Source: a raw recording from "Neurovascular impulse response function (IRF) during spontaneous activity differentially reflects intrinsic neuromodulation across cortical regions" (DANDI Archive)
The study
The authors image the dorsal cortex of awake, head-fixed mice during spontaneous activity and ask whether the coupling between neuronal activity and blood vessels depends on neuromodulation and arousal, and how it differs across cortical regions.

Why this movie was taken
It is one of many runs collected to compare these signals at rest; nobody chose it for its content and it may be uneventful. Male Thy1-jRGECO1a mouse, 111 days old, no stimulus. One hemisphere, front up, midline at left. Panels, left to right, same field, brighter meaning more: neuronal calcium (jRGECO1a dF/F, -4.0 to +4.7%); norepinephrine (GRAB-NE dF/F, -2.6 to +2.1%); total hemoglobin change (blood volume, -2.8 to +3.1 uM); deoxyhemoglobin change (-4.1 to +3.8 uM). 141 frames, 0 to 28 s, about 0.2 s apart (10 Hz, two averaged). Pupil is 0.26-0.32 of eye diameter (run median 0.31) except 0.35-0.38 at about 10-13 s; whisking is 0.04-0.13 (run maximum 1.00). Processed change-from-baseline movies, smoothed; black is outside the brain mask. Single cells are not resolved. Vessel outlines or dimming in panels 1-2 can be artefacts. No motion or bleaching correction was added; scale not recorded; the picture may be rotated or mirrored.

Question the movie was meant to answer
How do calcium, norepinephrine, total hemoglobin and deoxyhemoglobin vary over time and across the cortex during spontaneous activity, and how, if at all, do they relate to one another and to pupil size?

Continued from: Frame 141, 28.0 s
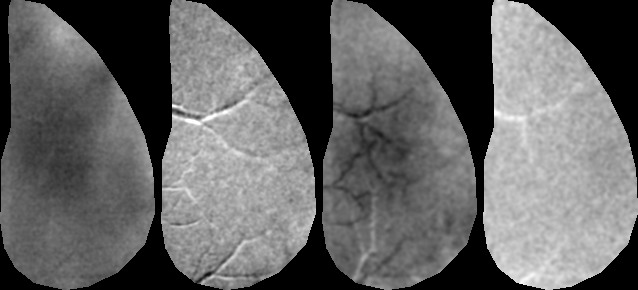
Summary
Excitatory neurons use oxygen and, with astrocytes and interneurons, normally relax arterioles; inflow raises total hemoglobin and washes deoxyhemoglobin from veins. Here local responses rode on hemisphere-wide vascular swings in a quietly awake mouse. Frontal and lateral activity at 0 s preceded filling by 0.8 s, and deoxyhemoglobin was low by 1.2-1.6 s. Blood volume was low at 4.8-5.0 and 7.6 s, with deoxyhemoglobin high near 5.3 and 8.8 s. Oxygenated inflow began at 9.2 s, before medial and posterior neurons burst from 9.4 s. That activity lasted almost 3 s, with crests at 9.8 s and, hemisphere-wide and largest, at 11.8 s. Probable posterior-medial arterioles filled strongly from 10.8 to 12.4 s while the pupil dilated, and lateral cortex was fullest at 12.0-12.6 s; deoxyhemoglobin was lowest near 11.4 s. An undershoot followed at 14.6-15.8 s, then refilling at 16.8-17.4 s, and further cycles to the end. At 28.0 s lateral cortex was refilling while deoxyhemoglobin was high. Norepinephrine showed no reliable release; frame-to-frame flicker, absorption and motion dominated its signal.

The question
Largely, except for norepinephrine and arousal. Calcium varied as brief regional bursts, total hemoglobin more broadly. Across the hemisphere calcium and total hemoglobin rose and fell together (r about 0.7, within 0.4 s), and deoxyhemoglobin moved oppositely, trailing total hemoglobin by about 0.4 s (r about -0.8). Both rose together at 7.6-8.8 and 27.0-27.4 s, so the relation is not fixed. After removing the hemisphere average, each region's blood volume followed its own calcium by 0.8-1.0 s (mean r 0.54; 0.03 when regions were mismatched), before, during and after the large burst. Hemisphere-wide losses at 7.4, 22.2-23.2 and 25.8-26.6 s were not explained by recent activity. The norepinephrine signal mirrored total hemoglobin with no delay (smoothed r -0.76), as residual absorption would, so its own relation is not answered. The one pupil dilation began about a second after the calcium burst; outside it, pupil size did not follow calcium or blood volume. One 28 s record cannot establish what arousal adds.

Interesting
1. Probable arterioles and the venous trunk briefly parted in the large hyperemia: the trunk was depleted at 10.2 s, arterioles were full by 10.8 s, and the trunk filled only by about 11.6 s. Otherwise their volumes rose and fell together. This could be filling passing from arteries to veins. Low confidence, because motion at the trunk contributes. Test with two-photon vessel diameters.

2. Local coupling was strongest in medial cortex (r 0.83 at 1.0 s), intermediate along the lateral margin (0.68) and weaker frontally and posterior-laterally (0.56, 0.42). Regions may differ in coupling, or the one large medial burst may dominate. Low confidence. Test with other runs and matched optogenetic activation across regions.

3. Medial-central activity was unrelated to lateral, probably somatosensory, activity outside the large burst (r about 0 to 0.2) but followed anterior-lateral and, less closely, frontal activity (0.7, 0.5). Lateral cortex may belong to a separate spontaneous network that joins only large bursts. Moderate confidence in the pattern, low in mechanism. Test with atlas-registered correlations across runs and a calcium-insensitive fluorophore control.

